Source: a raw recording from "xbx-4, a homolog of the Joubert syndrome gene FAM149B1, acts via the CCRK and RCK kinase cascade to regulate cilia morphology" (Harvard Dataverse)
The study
The authors film GFP-tagged XBX-4 in sensory cilia of live C. elegans, in amphid and AWA neurons of the head and phasmid neurons of the tail, in wild type and in dyf-18 mutants (DYF-18 is the worm's CCRK kinase).

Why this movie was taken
It is one of many recordings collected for kymographs and particle velocity measurements. The deposit also includes recordings filed as not moving or discarded, so movement should not be assumed here. This is a wild-type tail, imaged at the phasmid cilia. Grey is XBX-4::GFP, expressed from the xbx-4 promoter (promoter and tag order inferred from the file name). Dendrites and tissue autofluorescence may also appear; no label in the frames identifies individual structures. Single plane, one channel (488 nm), one panel, 148 frames 0.301 s apart, 0 to 44.2 s; 512 x 512 px at 0.133 µm per pixel. No stimulus is recorded; age, immobilisation and body orientation are unknown. Light smoothing, fixed contrast with gamma 0.5, bright spots may clip, no bleach correction. The stack was probably motion-aligned before deposit, so shifting black borders and whole-image jumps or rotations can be artefacts; out-of-plane events are not seen.

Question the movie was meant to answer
How is XBX-4::GFP distributed in wild-type phasmid cilia, and does any of it move along them during the recording?

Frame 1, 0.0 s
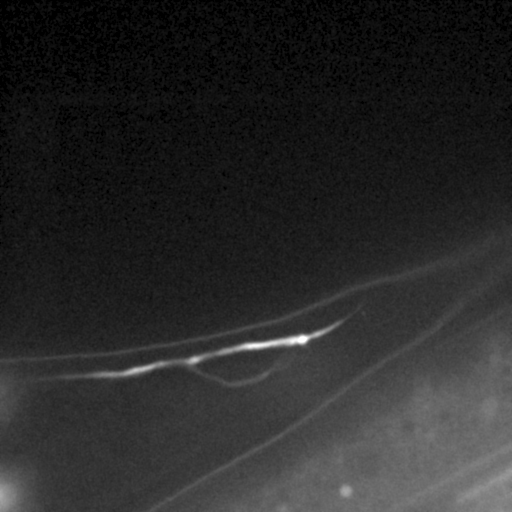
The phasmids are paired sensory organs in the tail. On each side, the PHA and PHB neurons send dendrites to a glia-lined pore, each ending in a cilium roughly 8-9 µm long. In C. elegans cilia generally, kinesin-II and OSM-3 carry intraflagellar transport (IFT) trains outward from the base, and dynein returns them. DYF-18/CCRK belongs to a kinase pathway that controls cilium length and IFT. This wild-type recording asks where XBX-4, the FAM149B1 homolog, resides and whether it travels like IFT cargo or stays put.

At the start, XBX-4::GFP fills a continuous but uneven process spanning roughly 45 µm, far longer than a cilium, so much of this is probably dendrite with cilia at one end. The protein is most concentrated just before and at a bright spot, beyond which the process tapers over about 8 µm. That length fits a cilium with its base at the spot, but no marker confirms this. A fainter process leaves the main one and loops back toward it, perhaps the partner neuron or another branch. Two smooth lines converge beyond the presumed cilium and are probably the two cuticle edges of the tapering tail. The bright granular tissue beyond the second edge therefore lies outside this tail, probably autofluorescence of a neighbouring worm or of another part of this one. Local peaks could be stable pools, overlapping processes or stretches better in focus; one frame cannot show transport.

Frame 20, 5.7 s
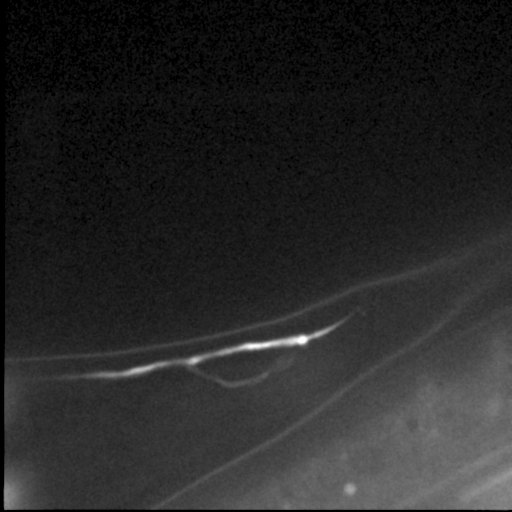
Most of the visible XBX-4::GFP stays in place over these 5.7 s. The bright spot at the presumed ciliary base, the concentrated stretch just before it, the peak where the faint process diverges and the swelling farther up the presumed dendrite all keep their positions along the process. In C. elegans cilia, IFT typically runs at about 0.5-1.3 µm/s (PMC3112216), so a train would have covered roughly 3-7 µm. These peaks therefore are not travelling trains; they are more likely retained protein or thicker, overlapping or better-focused stretches of neurite.

A small moving fraction rides on this resident pool. From about 4 s, a faint brightening, roughly a tenth above the local signal, moves outward from about 3 µm past the base and is about 4.5 µm out by 5.7 s, at about 0.9 µm/s. This speed and direction fit an anterograde IFT train carrying XBX-4, although no IFT marker is present to confirm it. The far dendrite end looks slightly fainter. The tail creeps headward at about 0.1 µm/s relative to the stationary tissue beside it, so slight tilt or defocus, or bleaching, explains this better than loss of XBX-4.

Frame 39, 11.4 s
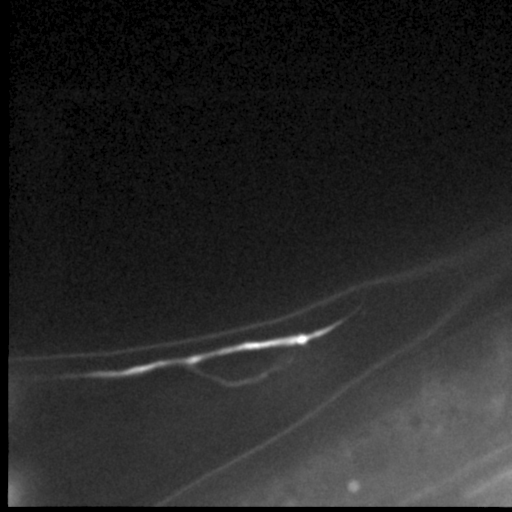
Most visible XBX-4::GFP again stays where it was, while a small fraction keeps moving outward along the presumed cilium. Over these 5.7 s the ciliary base, the concentrated stretch before it, the peak at the branch point and the dendritic swelling all hold their spacing, so these peaks are more securely resident accumulations or structural features than slow-moving cargo.

The faint brightening already under way continues from about 4.5 to nearly 7 µm beyond the base by about 8 s, and a weaker one passes 4 µm at about 8.5 s. Both travel at roughly 0.9 µm/s, between typical middle- and distal-segment IFT speeds (PMC3112216), and no comparable inward movement stands out. This is probably anterograde IFT carrying a minority of the XBX-4.

The outermost segment, broken and faint at 5.7 s, comes and goes and ends the interval as a thin continuous line reaching about 9 µm, at times with a fainter extension angling toward the cuticle. Reappearance along its whole length within a frame or two suggests the distal cilium tilting through focus, not growth. Its return argues against bleaching or loss of protein as the cause of the earlier dimming there, and suggests that sparse XBX-4 reaches close to the tip.

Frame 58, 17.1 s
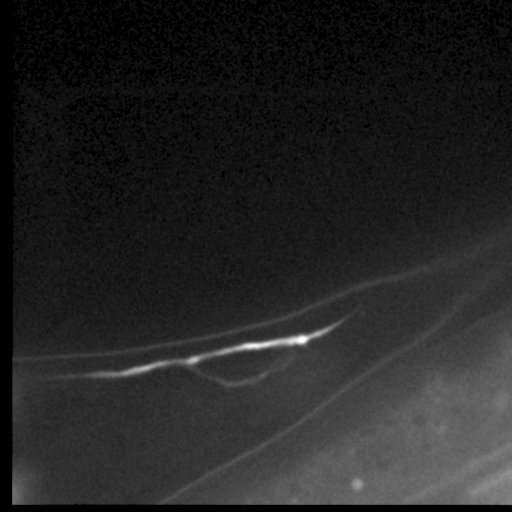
The neuron keeps its main XBX-4::GFP pools in place for a third interval. The presumed ciliary base, the stretch just before it, the branch-point peak and the dendritic swelling stay the same distance apart. The stretch before the base has dimmed by about a tenth since the start, but the surrounding tissue glow has dimmed by a similar fraction, so mild bleaching or focus change explains this better than loss of XBX-4.

A faint brightening again moves outward along the taper, passing 4 µm beyond the base at about 14.8 s at roughly 0.95 µm/s. It is less than a tenth above the resident signal. Its speed matches the earlier outward movements, so it is probably another anterograde IFT train, though a single track this weak is less certain. Most visible XBX-4 still behaves as a resident population.

The dendrite's far end shows no clear recovery or delivery: its thin line stays about as faint as before, and no bright front travels along it. The tail goes on creeping headward at about 0.1 µm/s relative to the stationary tissue beside it, so slow refocusing of the tail remains a likely cause of small brightness changes.

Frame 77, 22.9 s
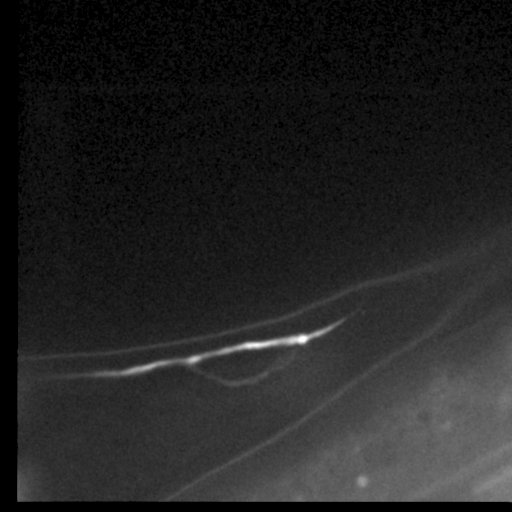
The phasmid neuron keeps XBX-4::GFP in the same places for a fourth interval. The presumed ciliary base, the concentrated stretch before it, the branch-point peak and the dendritic swelling are unchanged in spacing and shape. A possible outward movement passes 4 µm beyond the base at about 22 s at roughly 0.95 µm/s, but here outward movement does not stand out clearly from other fluctuations, so continued IFT of XBX-4 is only suggested. A faint signal about 9 µm beyond the base also stays put, consistent with a little XBX-4 remaining near the tip.

The faint looping process dims by a little under a tenth while the main process beside it does not. It probably lies at a slightly different depth and is drifting out of focus, rather than losing XBX-4. The whole tail, cuticle included, has crept about 0.7 µm headward relative to the stationary tissue beside it in these 5.7 s, at the same 0.1 µm/s as before. A steady rate suggests slow slip or drift of the tail rather than separate movements.

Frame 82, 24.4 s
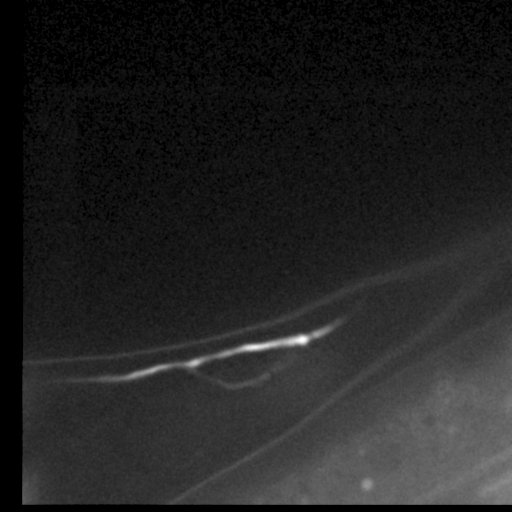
The tail twitches, but the phasmid neuron does not visibly redistribute XBX-4::GFP. Most of the change comes in the last 0.3 s: the presumed dendrite swings about 1.4° around the ciliary base, the base moves about 0.6 µm relative to the stationary tissue beside the tail, and the tail outlines near the cilium blur and change angle. Neuron and cuticle changing together, that fast, points to a small bend or tilt of the tail, probably from body-wall muscle in a living, imperfectly immobilised worm. Because the adjacent tissue does not move, it provides a fixed reference showing that the tail itself moved; alignment on the bright process merely transfers the shift to everything else.

The presumed cilium's distal taper becomes broader and blunter, and the faint signal near its tip fades into haze. Because the neighbouring cuticle blurs as well, defocus is likelier than XBX-4 leaving the tip or the cilium shortening. The resident pools at the base, before it and at the branch point persist, with no spot travelling between them. A kymograph should treat this jump as motion, not transport.

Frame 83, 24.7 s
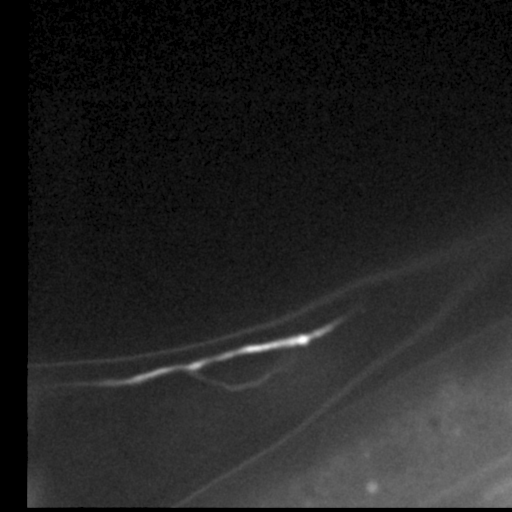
The tail is still moving, and the phasmid neuron swings with it rather than redistributing XBX-4::GFP. Within 0.3 s the presumed dendrite turns another 1.5° about the ciliary base, and the base moves roughly 0.8 µm, headward and away from the stationary tissue beside the tail. The dendrite's far bend also comes about 0.2 µm closer to the branch-point peak, while the peak-to-base spacing holds. A change this small is near measurement error, and slight tilt of the dendrite in depth could produce it; a whole stretch shifting together is not a moving particle.

The distal taper narrows again, and a faint signal returns near the presumed ciliary tip. Recovery within one frame is too fast for IFT to refill about 9 µm, so it supports the earlier reading that defocus, not loss of XBX-4 or ciliary shortening, blunted the taper. The resident pools at and before the base persist.

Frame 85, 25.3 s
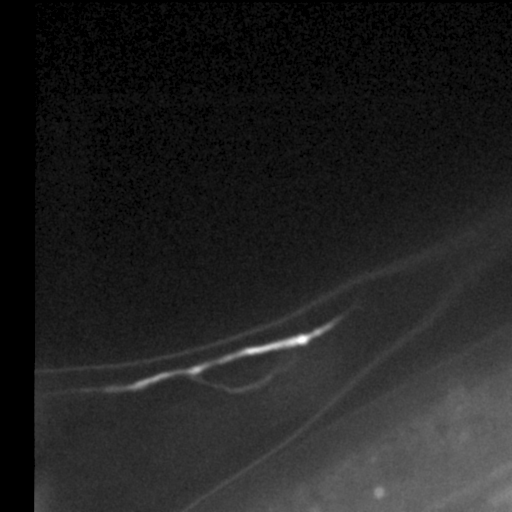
The tail keeps bending, and it carries the phasmid neuron with it rather than moving XBX-4::GFP along it. Over 0.6 s the presumed dendrite pivots further about the ciliary base, by about 0.6 µm at the branch point and 0.9 µm at the far bend, while the cuticle beside it swings the same way and steepens beyond the cilium. The base moves about 1.1 µm headward and away from the granular tissue beside the tail, which stays still, and a darker wedge opens between that tissue and the tail's cuticle. The two are therefore separate bodies, and this is real flexing of the tail, probably by muscle, not alignment error alone.

The speed, about 2 µm/s, exceeds typical IFT speeds and involves whole tissues. Base-to-branch spacing holds, but the far bend comes about 0.3 µm closer to the branch point and the dendrite's far end fades almost completely. Together these suggest the far dendrite tilting out of the focal plane, which foreshortens it, rather than true shortening. The faint signal near the presumed tip persists about 9 µm out, and no spot travels along the taper.

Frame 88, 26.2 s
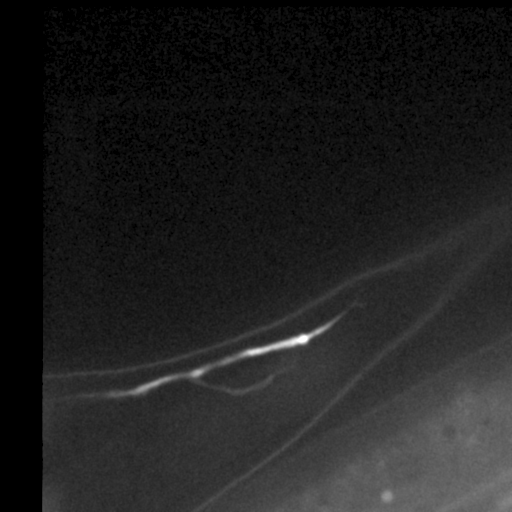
The tail keeps flexing in the same direction, but more slowly, and still carries the phasmid neuron without visibly moving XBX-4::GFP along it. Over 0.9 s the presumed dendrite pivots about the ciliary base by another 0.4 µm at the branch point and roughly 0.7 µm at its far bend, with the neighbouring cuticle following. The base moves about 1.2 µm farther headward and away from the stationary body beside the tail, at roughly 1.3 µm/s instead of 2, and the gap between them widens. A smooth, slowing displacement fits one bend winding down, probably as body-wall muscle nears the end of a contraction or relaxation, although slip in the mount remains possible.

The distances from base to branch point and from base to bend change by no more than about 0.3 µm, so the neurite swings with little measurable stretch. The distal taper thins and its faint signal, about 9 µm beyond the base, sharpens after briefly dimming, showing a small fork at its end. Refocusing explains this better than delivery, since no spot travels outward.

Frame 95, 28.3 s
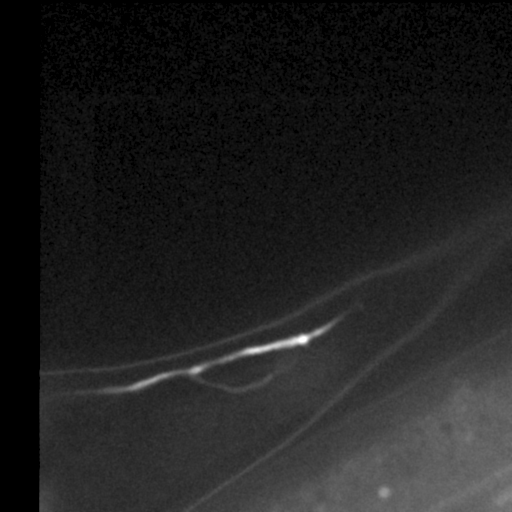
The tail reaches the limit of its bend, pauses and starts to swing back, carrying the phasmid neuron while its main XBX-4::GFP pools stay in place. The presumed dendrite turns a last fraction of a degree to about 18° at 26.5 s, barely moves for about a second, and then turns back. By 28.3 s it has lost about 2°, half of that in the last 0.3 s. From 27.7 s this return carries the branch point about 0.3 µm and the far bend 0.5 µm, with the neighbouring cuticle following, and the base begins to approach the stationary body beside the tail again. A bend, pause and accelerating return fit body-wall muscle contracting and then relaxing, or opposing muscle taking over; elastic recoil in the mount could contribute.

The base-to-branch and branch-to-bend distances hold, so there is no sign of slack being taken up. The signal near the presumed ciliary tip turns hazy again, as in earlier focus changes, and no spot travels along the taper.

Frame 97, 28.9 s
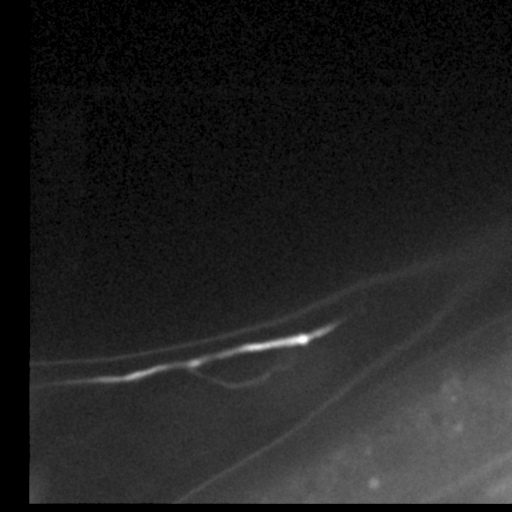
The tail's return swing speeds up, and it carries the phasmid neuron as a unit without redistributing its main XBX-4::GFP pools. Over 0.6 s the presumed dendrite turns back about 3.5° around the ciliary base, moving roughly 0.9 µm at the branch point and 1.4-1.5 µm at its far bend, with the neighbouring cuticle following. The base moves about 1.8 µm tailward and toward the stationary body beside the tail, closing much of the gap that the bend had opened. At nearly 3 µm/s, this is the fastest displacement so far, which fits active muscle or sudden elastic release better than slow drift.

Base-to-branch distance holds, and branch-to-bend distance lengthens by about 0.3 µm, recovering part of its earlier loss. The proximal taper briefly broadens about 3 µm beyond the base, but tail outlines blur at the same moment and no spot continues outward, so this is probably defocus rather than an IFT train. The presumed ciliary tip then fades as the dendrite's far end regains nearly its starting brightness. This suggests the tail tilting back through focus, with the dendrite now better focused than the tip.

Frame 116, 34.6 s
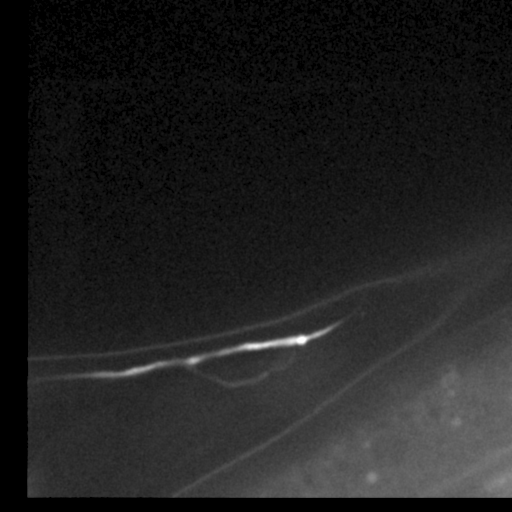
The tail completes its return and comes nearly to rest, while the phasmid neuron keeps its main XBX-4::GFP pools in place. Most of the shift occurs in the first second: about 0.4 µm at the branch point, 0.6 µm at the dendritic bend and 0.8 µm at the base relative to the body beside the tail. The dendrite loses about 1.7° and regains its resting slope, and the cuticle beyond the cilium flattens where it had earlier steepened. The slowing end of a return fits body-wall muscle relaxing or elastic recoil. After that only a headward creep of about 0.1 µm/s remains, the same direction and rate as before the twitch.

The presumed distal cilium partly sharpens again, with its faint signal once more about 9 µm from the base. This supports tilt through focus rather than XBX-4 loss. The branch-to-bend distance returns to within about 0.1 µm of its resting value, which also favours a temporary tilt. About 5 s of near stillness follow, enough for a typical IFT train to cover 2.5-6 µm, but no outward movement stands out along the taper. Trains weaker than the earlier ones remain possible.

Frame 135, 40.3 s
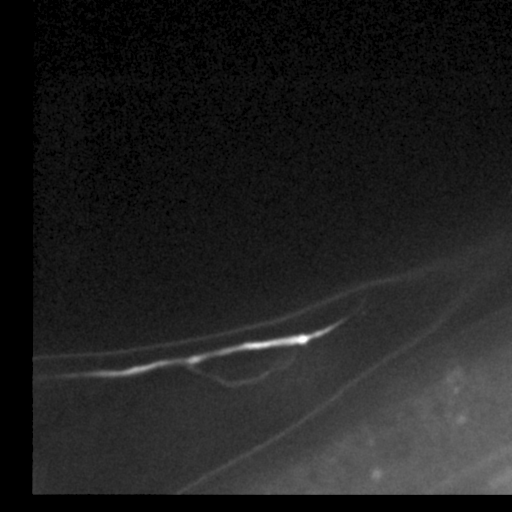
The tail is nearly at rest, and the phasmid neuron still holds its main XBX-4::GFP pools in place. The ciliary base, branch-point peak and dendritic bend keep their spacing to within about 0.1-0.2 µm. The tail creeps about 0.7 µm headward over 5.7 s relative to the stationary body beside it, at about 0.1 µm/s. The same creep, in the same direction, was already present during the quiet first 23 s, so it is probably steady slip or drift of the tail rather than settling after the twitch.

The presumed distal cilium comes and goes faintly. Besides the signal about 9 µm out, a very thin line now reaches nearly 10 µm from the base and angles toward the cuticle. A similar angled line appeared at about 7-11 s and again around 24 s, so it is probably a real structure, such as the bent end of this cilium or its partner heading for the pore, coming into focus. In phasmid cilia generally, the last 1-2 µm is often bent out of the focal plane (PMC5331336). It does not show growth or delivery, because no spot can be followed outward along the taper in this interval. Weak trains within the bright pool remain possible.

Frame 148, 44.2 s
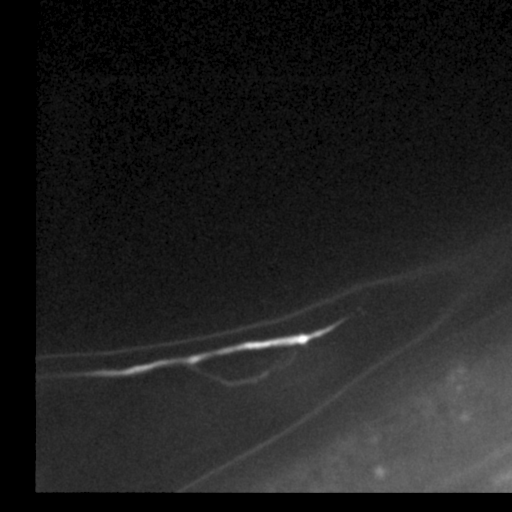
The phasmid neuron ends the recording with its main XBX-4::GFP pools where they began: at the presumed ciliary base, just before it and at the branch point. The tail still creeps headward, about 0.5-0.6 µm relative to the body beside it over 3.9 s, continuing the slow drift present through every quiet stretch.

The thin line angling toward the cuticle at 40.3 s is gone, leaving a faint double signal about 9 µm from the base, beyond a dim gap in the taper. A fork like this was also visible when the tip came into focus during the twitch, so the line and the double signal are probably parts of one real ending seen at changing focus. They might be the tips of PHA and PHB, or one tip bending toward the pore, but nothing here identifies them.

Over 44 s, XBX-4 is predominantly resident, concentrated near the base and sparse distally. A minor part moved outward at about 0.9 µm/s in the early quiet period, most clearly from about 4 to 15 s. No such movement stands out since the tail returned to rest, perhaps because trains were fewer or the distal cilium is now less well focused. Return movement, and exchange within the pool, remain unresolved.

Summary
Phasmid neurons sense the environment through cilia supplied by intraflagellar transport (IFT). Here XBX-4::GFP marks a process of roughly 45 µm, probably mostly dendrite. Its strongest pools lie at the presumed ciliary base and along about 7 µm before it, with sparse signal to about 9 µm beyond. These pools hold their positions throughout. During the quiet first 23 s, faint brightenings also move outward along the presumed cilium at about 0.9 µm/s, most clearly between about 4 and 15 s.

From about 24.4 s the tail twitches, probably through body-wall muscle, though mount slip is possible. The presumed dendrite turns from about 11° to a maximum of 18° at 26.5 s, pauses for about a second, then swings back to about 11° by 30 s. The base moves about 4 µm headward and away from a stationary granular body beside the tail, then returns most of the way. That body lies outside the tail's cuticle and is probably a neighbouring worm or another part of this one. The far dendrite and distal cilium fade and reappear with the twitch, probably through focus. A slow headward creep of about 0.1 µm/s runs through the quiet periods both before and after it.

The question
Largely answered. XBX-4::GFP is enriched at and just before the presumed base, extends through much of the dendrite, and is sparse distally. The 0.0, 17.1 and 44.2 s frames show this best, although no marker confirms the base or separates PHA from PHB.

Most visible XBX-4 is resident, but a minority moves. In the first 15-17 s, brightenings of roughly 6-14% above the local signal travel outward at 0.85-0.95 µm/s, between the middle-segment (about 0.75-0.8 µm/s) and distal-segment (about 1.2-1.3 µm/s) IFT speeds reported for worm cilia (PMC3112216). Comparable outward movement does not appear in the dendrite or in the background beside the cilium. This is probably anterograde IFT. From 17 to 24 s it is only suggested, and from 30 to 44 s none stands out. No inward movement was convincingly detected, but retrograde trains may be too faint. The 24-30 s displacements are tissue movement and cannot count as transport.

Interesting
1. XBX-4 may have two populations: a large retained pool and a small fraction riding outward trains without clear return traffic. Moderate confidence in the outward movement, low in the absence of return. Two other wild-type recordings share the base-rich profile but did not clearly reproduce the movement. Photobleach the base or distal cilium and film XBX-4 with an IFT marker, in wild type and dyf-18.

2. During the twitch the dendritic bend lies about 0.6 µm closer to the branch point and recovers by about 30 s, while base-to-branch distance holds. The far dendrite loses focus at the same time, so tilt in depth is likelier than local buckling. Moderate confidence; fast 3D imaging of a membrane marker would distinguish these.

3. The faint loop leaves about 15 µm before the base and returns near it, and the distal end sometimes appears forked, with a thin line angling toward the cuticle. These may be a partner dendrite and the two ciliary tips. Moderate confidence in their course, low in identity. Test with PHA- and PHB-specific markers, endogenous XBX-4 tagging and z-stacks.

